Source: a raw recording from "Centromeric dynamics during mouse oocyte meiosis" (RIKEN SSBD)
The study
The collection holds confocal time-lapses on SUMO, PIAS ligases, Sgo2 and PP2A at centromeres, and on centromeric cohesion, in mouse oocytes.

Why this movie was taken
It is one of several recordings of oocytes expressing mNeonGreen-PIAS1(dn), the dominant-negative C350S form of this SUMO ligase; other oocytes in the collection express mNeonGreen-CENP-C. It was not selected for what it shows and may be uneventful. Left panel: fluorescence, with the PIAS1(dn) fusion in green and H2B-mCherry (chromosomes) in magenta, a maximum projection of 10 planes 2.7 µm apart, so depth is lost. Right panel: transmitted light, middle plane only. The field is 30 µm wide at 0.068 µm per pixel. There are 59 frames, about 15 min apart, from 0 to 872.7 min; the meiotic stage at the first frame is not recorded. Images are smoothed, gamma 0.8, with one fixed contrast per channel for this movie, so a weak channel can show mostly background. Bleaching is uncorrected. Jumps of the whole field are probably the microscope re-centring on the chromosomes.

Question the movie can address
Where is the PIAS1(dn) fusion over time, and what do the chromosomes do in an oocyte expressing it?

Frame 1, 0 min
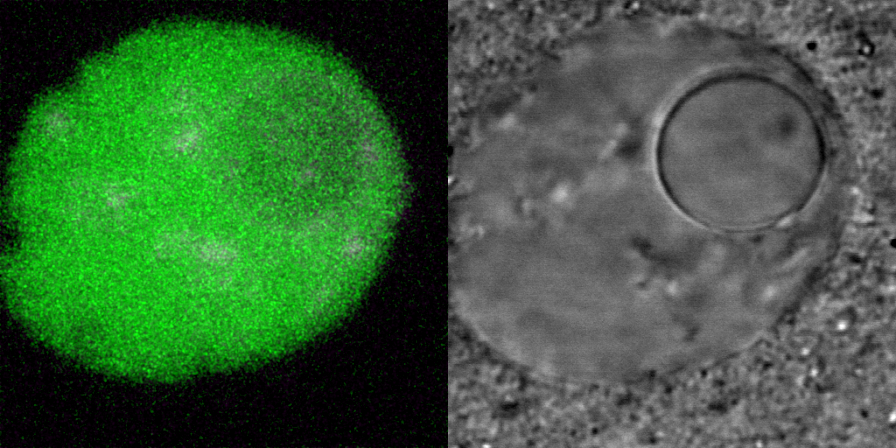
This mouse oocyte is still in prophase I: its large nucleus, the germinal vesicle, is intact, about 27 µm across, with a smooth nucleolus about 10-11 µm wide inside it and granular cytoplasm outside. Whether it is still arrested or already released cannot be told from one frame. The homologous chromosomes are held in bivalents by crossovers and by cohesin between sister chromatids. When CDK1 becomes active, the envelope breaks down, chromosomes condense, and a spindle aligns the bivalents. Separase then cuts cohesin along the arms, while Sgo2 and PP2A protect it at centromeres, so homologues part and sisters stay together until meiosis II. SUMO ligases such as PIAS1 modify chromatin and centromere proteins. The C350S mutant should lack ligase activity and probably competes with the endogenous enzymes for their substrates, so the experiment asks whether the chromosomes can still complete these steps.

For now, PIAS1(dn) fills the nucleoplasm, stops sharply at the nuclear boundary and is weaker over the nucleolus, so it is imported and retained but largely kept out of the nucleolus. It forms no clear centromeric foci, although the strong soluble pool could hide them. H2B marks a few diffuse, scattered patches and a faint rim around the nucleolus, rather than compact bivalents, so condensation is not far along. Chromatin gathered around the nucleolus is typical of full-grown mouse oocytes and largely predicts that they can resume meiosis (PMC10380668).

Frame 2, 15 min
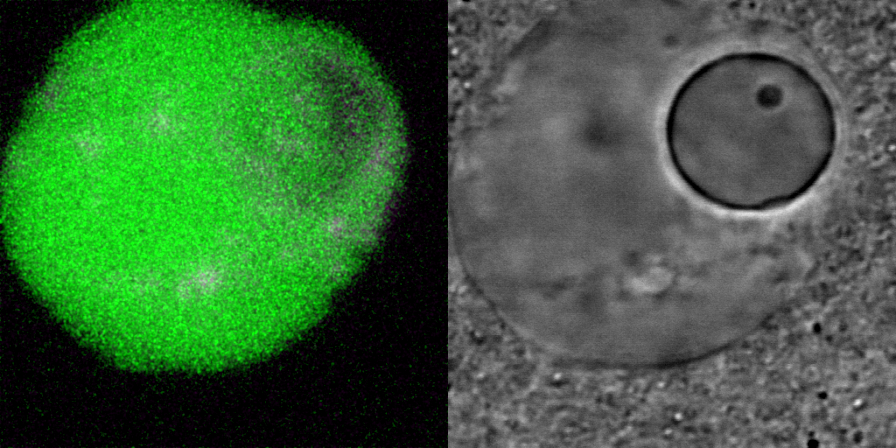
The germinal vesicle is still intact, so the oocyte has not yet passed nuclear envelope breakdown. PIAS1(dn) still stops sharply at the nuclear edge, and cytoplasmic granules remain outside a smooth boundary. Import and retention therefore still hold the ligase mutant in the nucleoplasm. Its signal is about 10% brighter across the nucleus, which could mean continued synthesis and import, but a shift in imaged depth could also explain it.

The nucleolus keeps its size and round outline, with no sign of the disassembly that usually accompanies meiotic resumption. The small round inclusion inside it, probably a nucleolar cavity, was already faintly present and is now in better focus. H2B patches remain diffuse and sit in different positions, and the chromatin rim around the nucleolus persists, with more chromatin beside it toward the nuclear edge. The brightest patch coincides with a pale body in transmitted light, probably a chromatin clump. Neither compact bivalents nor PIAS1(dn) foci have appeared.

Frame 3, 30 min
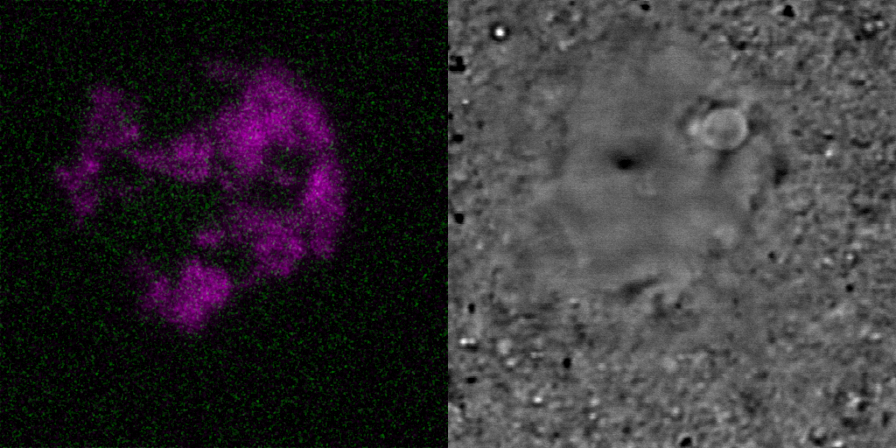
The oocyte has resumed meiosis: its germinal vesicle broke down between these two frames. The smooth nuclear boundary is gone, leaving a clear, ragged-edged zone that cytoplasmic granules have not yet fully invaded. The large nucleolus has disassembled too. A round body about 3 µm wide may be its remnant. CDK1 probably drove both by phosphorylating envelope and nucleolar proteins.

PIAS1(dn) has left the nuclear region, falling more than tenfold there, while the surrounding cytoplasm, almost empty of it before, has become brighter. A soluble nuclear pool has therefore spread through a cytoplasm more than tenfold larger; degradation could add to the loss, but bleaching would neither act so abruptly nor brighten the cytoplasm. No PIAS1(dn) enrichment remains on chromatin, so any bound fraction is below detection here.

H2B now marks broad, irregular masses, some in an arc, over about 19 µm. They are brighter and denser than the patches and nucleolar rim seen before, so chromatin is condensing and gathering as the nucleolus disappears. Individual bivalents are not resolved.

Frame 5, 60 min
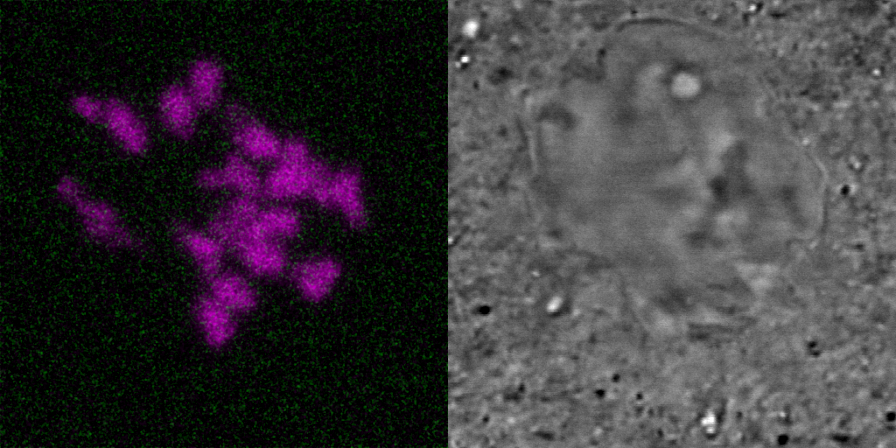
The chromatin is condensing into separate chromosomes, as expected early in prometaphase I. Over 30 min the broad H2B masses broke up into compact, brighter bodies, the peripheral ones about 2-3 µm wide and probably single bivalents. Others still overlap in the projection, so the expected 20 cannot be counted. CDK1-driven condensin loading probably underlies this compaction, and expressing PIAS1(dn) has not prevented it.

The bivalents have not congressed: they still span about 20 µm, with most clustered on one side and a few scattered opposite. Microtubules are unlabelled, but this spread suggests that spindle forces have not yet gathered them.

Cytoplasmic granules remain excluded from the clear zone, which is now partly bordered by thin lines, perhaps residual envelope or ER membrane. The presumed nucleolar remnant looks smaller, about 2 µm, although focus has changed. PIAS1(dn) stays dim and evenly dispersed, equal on the chromosomes and beside them, with no foci, so its loss from the nuclear region is sustained.

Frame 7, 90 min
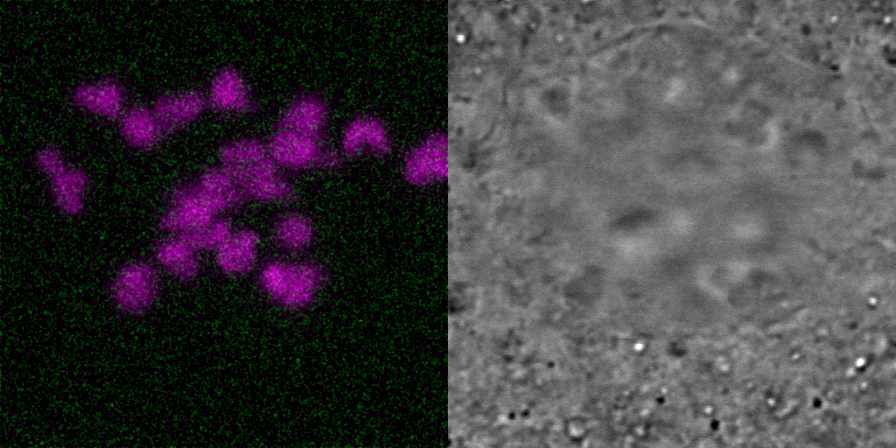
The bivalents are moving apart rather than congressing, so the oocyte is still in early prometaphase I about an hour after envelope breakdown. The chromosome group has widened from about 20 µm to at least 27 µm, with one body reaching the edge of the field. More bodies, each about 2.5-3 µm wide, now stand alone around a central band that still overlaps. One is notched, a shape that a bivalent could take where homologues are joined by a crossover.

In other mouse oocytes, a growing ball of microtubules carries bivalents outward before they congress, which could be starting here. The clear zone has also broadened and its thin membrane-like lines have moved outward and become less complete, so the chromosomes may instead be drifting with the loosening nuclear remains. Rotation could add to the apparent spread. The presumed nucleolar remnant is no longer recognisable in this plane.

PIAS1(dn) shows no chromosomal foci. Its expression has not prevented the bivalents from individualising.

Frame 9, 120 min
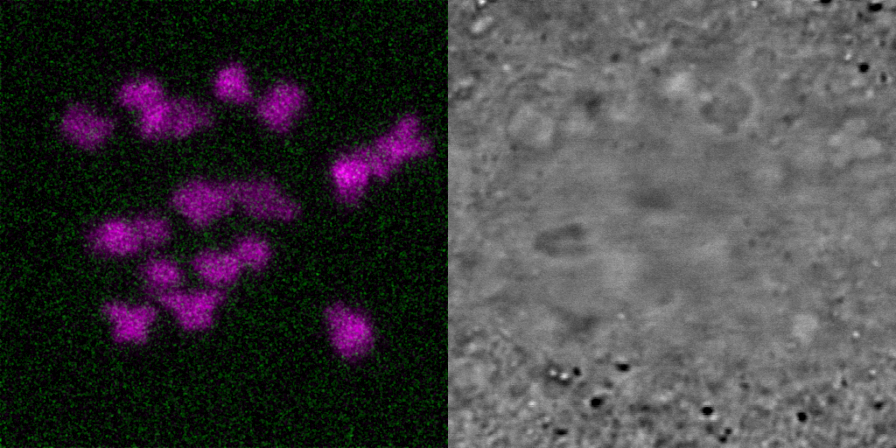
The bivalents keep separating from one another, but the group as a whole has stopped widening, so the oocyte remains in prometaphase I without a metaphase plate. The overlapping central band opened into smaller bodies by 105 min, and these have since regrouped. The bivalents still span about 25 µm, and the one at the field edge has come back into view beside a neighbour, although re-centring could contribute.

Many bivalents now lie around chromatin-poor gaps. In other mouse oocytes, bivalents are pushed to the surface of a microtubule ball and form a belt before congressing. That may be starting here, but several still project over the middle and no clear belt is resolved. The clear zone has become smoother and faintly streaked, perhaps with microtubules, though they are unlabelled. The membrane-like lines have largely gone from this plane, making simple drift with them less likely.

Some bivalents look triangular or lobed, as chiasma-linked homologues can, but overlap could mimic this. PIAS1(dn) still forms no foci.

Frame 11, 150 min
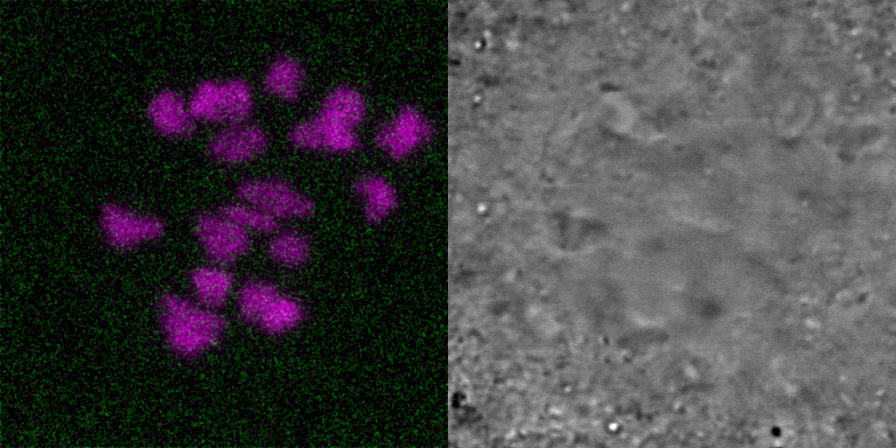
The bivalents are still being rearranged rather than aligned, so the oocyte remains in prometaphase I about two hours after envelope breakdown. The group's long dimension has shrunk modestly, from about 25 to 22-23 µm, largely because what appears to be the outlying bivalent moved several micrometres toward its neighbours, mostly in the first half of the interval. Microtubules could be pulling or sliding it inward, although rotation of the group could also shorten the projected distance.

No belt or metaphase plate has formed: bivalents still occupy the middle as well as the edges. The central ones are dimmer, so they may lie deeper than the rest, as expected if bivalents coat a three-dimensional microtubule ball, but the projection cannot establish this.

Several bivalents are elongated, and one tapers toward the group, which could reflect tension across chiasmata or simply orientation. The clear zone persists with faint streaks. PIAS1(dn) remains dispersed, without chromosomal foci, and its diffuse signal has risen slowly since breakdown, perhaps through continued translation.

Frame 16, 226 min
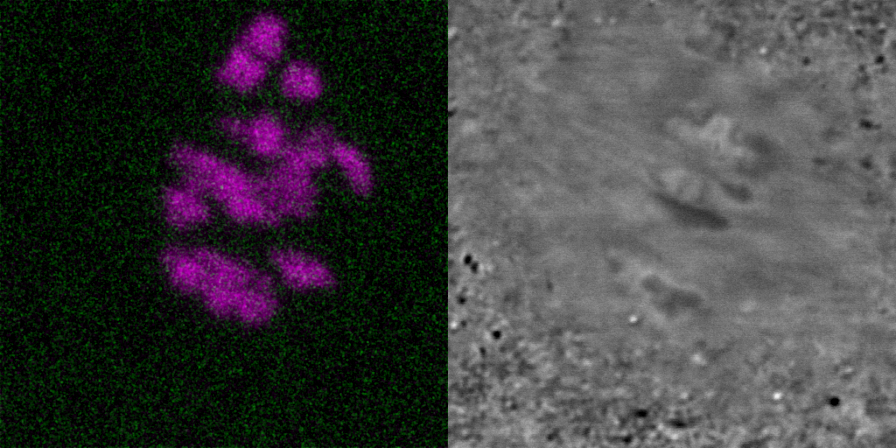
The spindle is probably becoming bipolar and starting to stretch the bivalents between its poles, about 3.3 hours after envelope breakdown. The bivalents gathered along one axis: their spread fell from about 22 to 14 µm, mostly by 181 min, while their perpendicular spread stayed near 21 µm. Since then the band has loosened and tightened again without further net narrowing, so this is partial congression rather than a metaphase plate.

Many formerly rounded bivalents are now elongated and roughly parallel, along the band's shorter dimension. The clear zone's faint streaks run much the same way and have sharpened, probably reflecting aligned microtubules. Homologues pulled toward opposite poles but held by chiasmata and arm cohesin would look like this. Overlap may exaggerate the longest bodies, and rotation could contribute to narrowing, but neither readily explains the shared orientation. Several bivalents remain compact, so attachment is probably uneven.

PIAS1(dn) shows no chromosomal foci, and its expression has not prevented this rearrangement.

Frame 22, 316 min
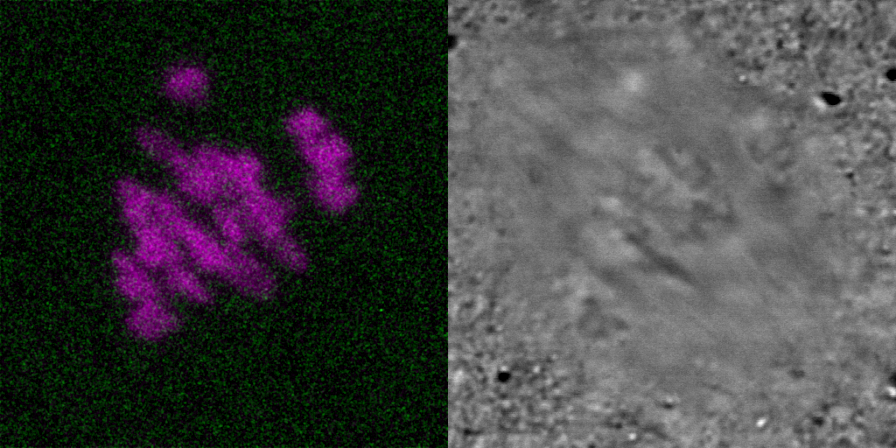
The spindle is now holding most bivalents under tension across a shared axis, but alignment is unstable, so the oocyte is still in prometaphase I nearly five hours after envelope breakdown. The bivalents gathered into a band only about 7 µm across by 286 min, then loosened to roughly 11 µm. The band and the clear zone's streaks turned together, which supports the earlier reading of a bipolar spindle along that axis.

The stretched bivalents lie parallel to the streaks, as expected if kinetochores pull homologues apart while chiasmata and arm cohesin hold; overlap could exaggerate the longest. One bivalent-sized body lay off the band at 271 min and was no longer separate at 286 min. Another appeared off its opposite side by 301 min and persists, about 7 µm toward a presumed pole. Aurora kinases may be releasing incorrect attachments, although tilt of the band could contribute.

Homologues have not separated into two sets. PIAS1(dn) still forms no foci, and without a control this instability cannot be attributed to it.

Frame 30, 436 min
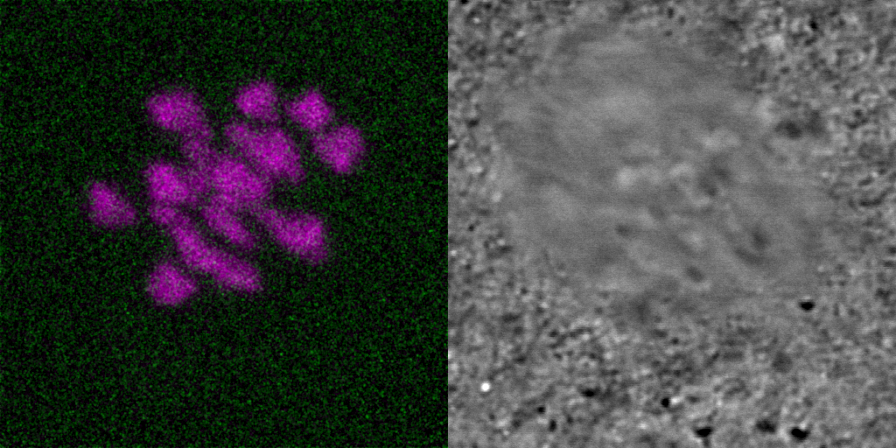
The bivalents stay loosely aligned, with no plate forming over two hours, so the oocyte is still in prometaphase I nearly seven hours after envelope breakdown. Counting the body that already lay off the band at 316 min, the group's spread along the presumed spindle axis has held near 14-15 µm; within it, the central band has broadened, mostly by 361 min.

Two populations coexist. Central bodies stay elongated and parallel, as expected for bivalents under tension, while several compact bodies about 3 µm wide sit around them, some of which were already compact earlier. These may lack tension or balanced attachment. An elongated body at one flank became two round ones between 376 and 391 min. Each carries about as much H2B as other single bivalents, and two bodies lay there at 316 min, so they are probably neighbouring bivalents that parted rather than univalents from a lost chiasma.

The clear zone has lost roughly a third of its area in the imaged plane and its streaks have faded, so the spindle has probably tilted toward the viewing axis or shortened. A tilted plate would project as a broader band, so part of the loosening may be a matter of view, although the mixed shapes suggest that attachment is also uneven. There is no ordered separation into two sets, arguing against anaphase, and PIAS1(dn) forms no foci.

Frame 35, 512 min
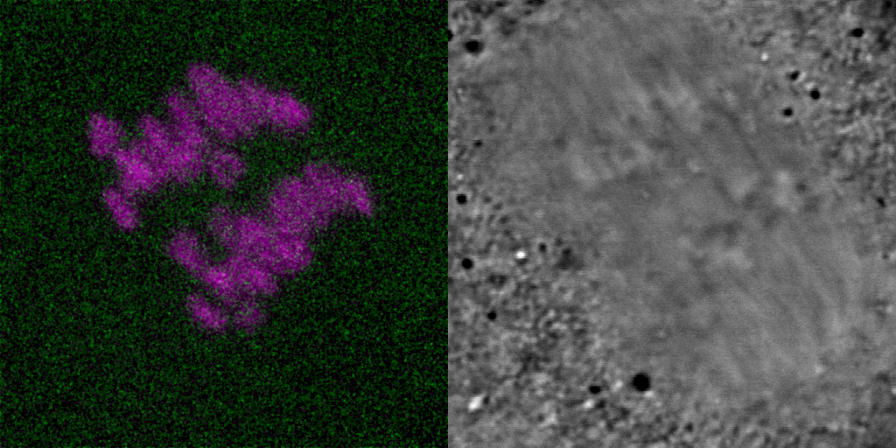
The oocyte has entered anaphase I: its homologues parted between these last two frames, about eight hours after envelope breakdown. Before that, the bivalents regained alignment. Over about 45-60 min the loose group tightened into a band roughly 7-9 µm across, drawing in most of the outlying compact bodies. The clear zone lengthened again and its streaks sharpened over the same time, so a spindle elongating or tilting back into view probably adds to the apparent tightening. Within the next 15 min this band became two sets about 9 µm apart, along the axis of the streaks. APC/C probably destroyed securin and cyclin B1, freeing separase to cut arm cohesin so the spindle could pull homologues apart.

The sets carry similar amounts of projected H2B, within about 10% of each other, so any imbalance is too small to see this way.

A small, dimmer body trails on the inner side of one set. It holds about as much H2B as an average separated homologue, so a lagging whole chromosome is likelier than a single chromatid, although overlap and depth limit this. Individual chromosomes cannot be counted, so equal segregation and intact sister centromeres remain unproven. PIAS1(dn) still forms no foci, and its expression has not blocked anaphase onset.

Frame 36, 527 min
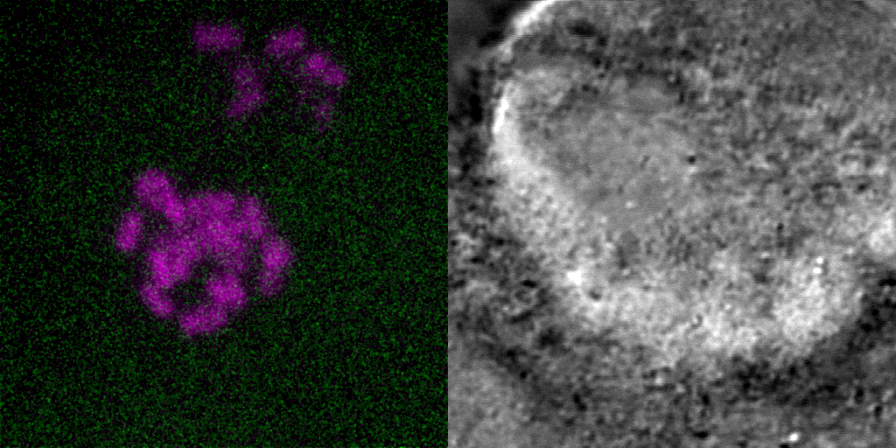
The oocyte is continuing anaphase I: its homologue sets, about 9 µm apart at 512 min, now lie roughly 13 µm apart in projection with a chromatin-free gap between them. Spindle elongation probably adds to the separation as arm cohesin no longer holds homologues together.

The sets look unequal, but this is probably a matter of depth. One is a rounded group about 11-12 µm wide with gaps inside, as if a plate of chromosomes had turned to face the viewer; the other shows only about half a dozen loosely spaced bodies, some dim. The two sets carried similar H2B 15 min earlier, and their combined signal has now dropped by more than a quarter, so the spindle has probably tilted and left part of the second set outside the imaged depth. One body there is bent, as a dyad with open arms joined at its centromere might be, though two chromosomes could overlap.

The oocyte's edge is now in view, so the spindle may have neared the cortex, although focus and field also changed. No polar body is evident, and PIAS1(dn) still forms no foci.

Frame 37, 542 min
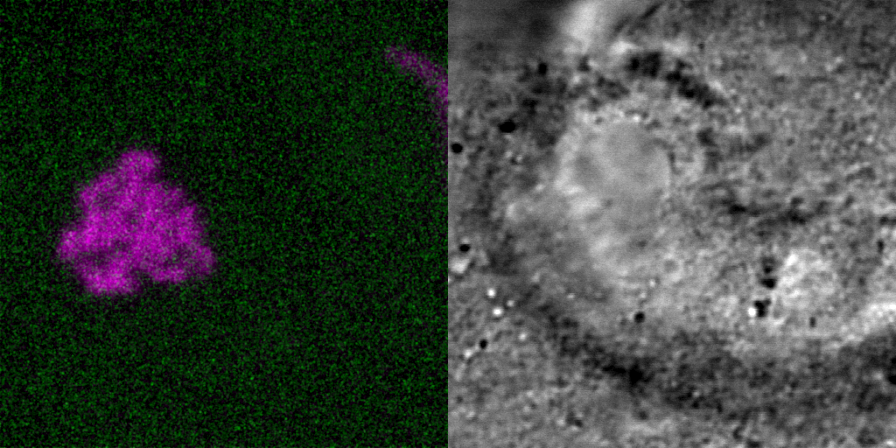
The oocyte is completing the separation of its homologues, in late anaphase or telophase I. The two chromosome sets are now at least 20 µm apart in projection, up from about 13 µm, with no H2B-marked chromatin bridging them. Spindle elongation probably contributes, but the axis between the sets has also turned by roughly 45°, so a spindle lying flatter in view could account for part of the gain.

The fully visible set has drawn together into a compact mass about 10 µm wide, with most of its internal gaps closed. Chromosomes commonly cluster this way at the end of anaphase, although a change in viewing angle could help. The other set appears as a dim, smooth, curved band cut off by the field edge, so it may be stretched, edge-on or partly out of depth; equal segregation still cannot be judged.

The clear zone is smaller and more rounded, perhaps as the spindle reorganises. The surrounding cytoplasm and cell edges have shifted, but no polar body or cleavage furrow can be identified securely. PIAS1(dn) forms no foci, and its expression has not prevented wide separation of the homologues.

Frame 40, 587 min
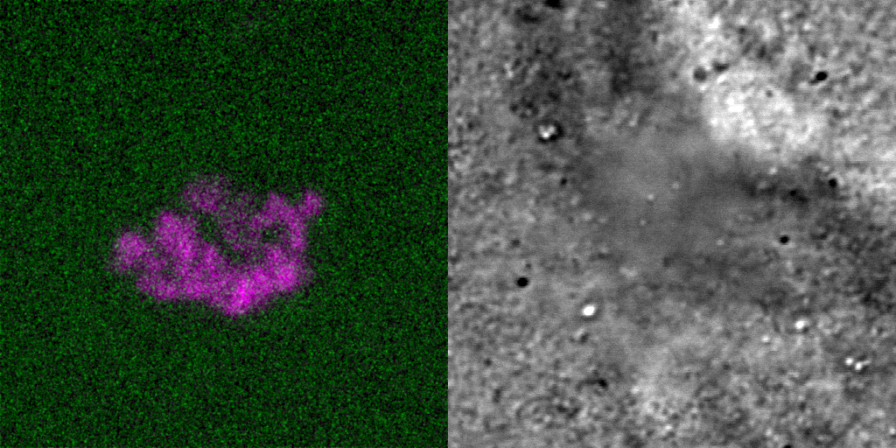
The oocyte is probably finishing meiosis I and entering meiosis II without forming an interphase nucleus. The retained homologue set stayed compact until 557 min, developed a chromatin-poor centre by 572 min, and has now opened into an irregular arc about 14 µm wide. Its outer chromosomes stand out as separate bodies, so they remain condensed; in other mouse oocytes, CDK1 activity recovers and a new spindle assembles around them. Such a spindle could be spreading these chromosomes, but a change in viewing angle could also open the arc.

Thin, converging lines appeared between the two sets at 557 min and were still recognisable at 572 min. They look like membranes meeting at a cleavage furrow, but polar body extrusion is not secure because the field and focus then shifted and the other set left view. No single chromatids are clearly resolved, so centromeric cohesion remains untested. PIAS1(dn) has neither re-accumulated around the chromosomes nor formed foci.

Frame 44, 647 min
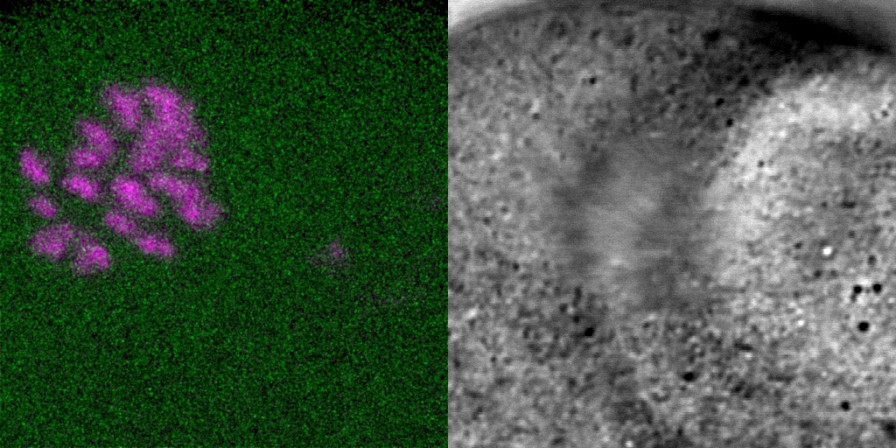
The oocyte has completed meiosis I: it has extruded a polar body and is now probably in prometaphase II. From 602 min a rounded, granular lobe with a distinct boundary lies beside the oocyte, and one homologue set projects into it at 602 and 632 min, leaving little doubt about cytokinesis. That set has now almost left the imaged depth. A small dim body lay near the boundary, apart from both sets, at 632 min. It has only about a third of the H2B of an average retained chromosome, so it could be a stray chromatid, or a polar body chromosome partly out of depth, as its neighbours there are equally dim.

The retained chromosomes first spread to about 20 µm by 602 min, then regrouped into a patch about 13 µm across by 632 min. A meiosis II spindle is probably gathering them, and streaks have reappeared in the neighbouring clear zone, but no metaphase plate has formed. Roughly 15 condensed, elongated bodies can be distinguished, plus an overlapping cluster, broadly compatible with 20 dyads. Widespread early loss of sister cohesion is therefore not evident, although chromatids are not resolved. PIAS1(dn) forms no foci, and its expression has not prevented polar body extrusion.

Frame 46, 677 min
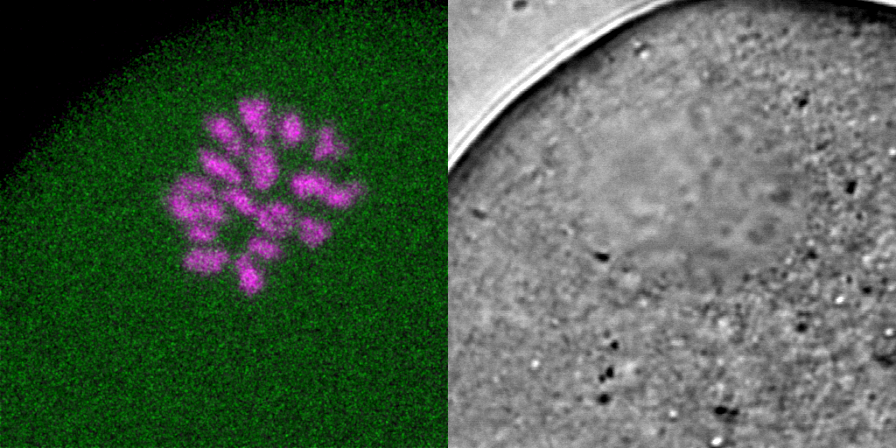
The retained chromosomes are still held together as condensed bodies in prometaphase II, or perhaps already on a metaphase II plate seen end-on. Their patch stayed about 13-15 µm wide; one body that sat apart at 662 min was no longer isolated by 677 min. The patch now looks like a rosette, with many outer chromosomes pointing outward and a clear, largely streak-free zone beneath it. A plate viewed along its spindle axis could look like this, but unaligned chromosomes flattened by projection could too.

About 16-18 bodies plus overlaps remain compatible with 20 dyads. No sister set has parted and no obvious shower of single chromatids has appeared, so centromeric cohesion probably holds.

PIAS1(dn) forms no foci and is as bright over the chromosomes as in the cytoplasm beside them. The oocyte's interior is far brighter than the medium outside it, so this diffuse signal is cellular, mostly dispersed fusion, perhaps with some autofluorescence. The polar body has left view after a field shift.

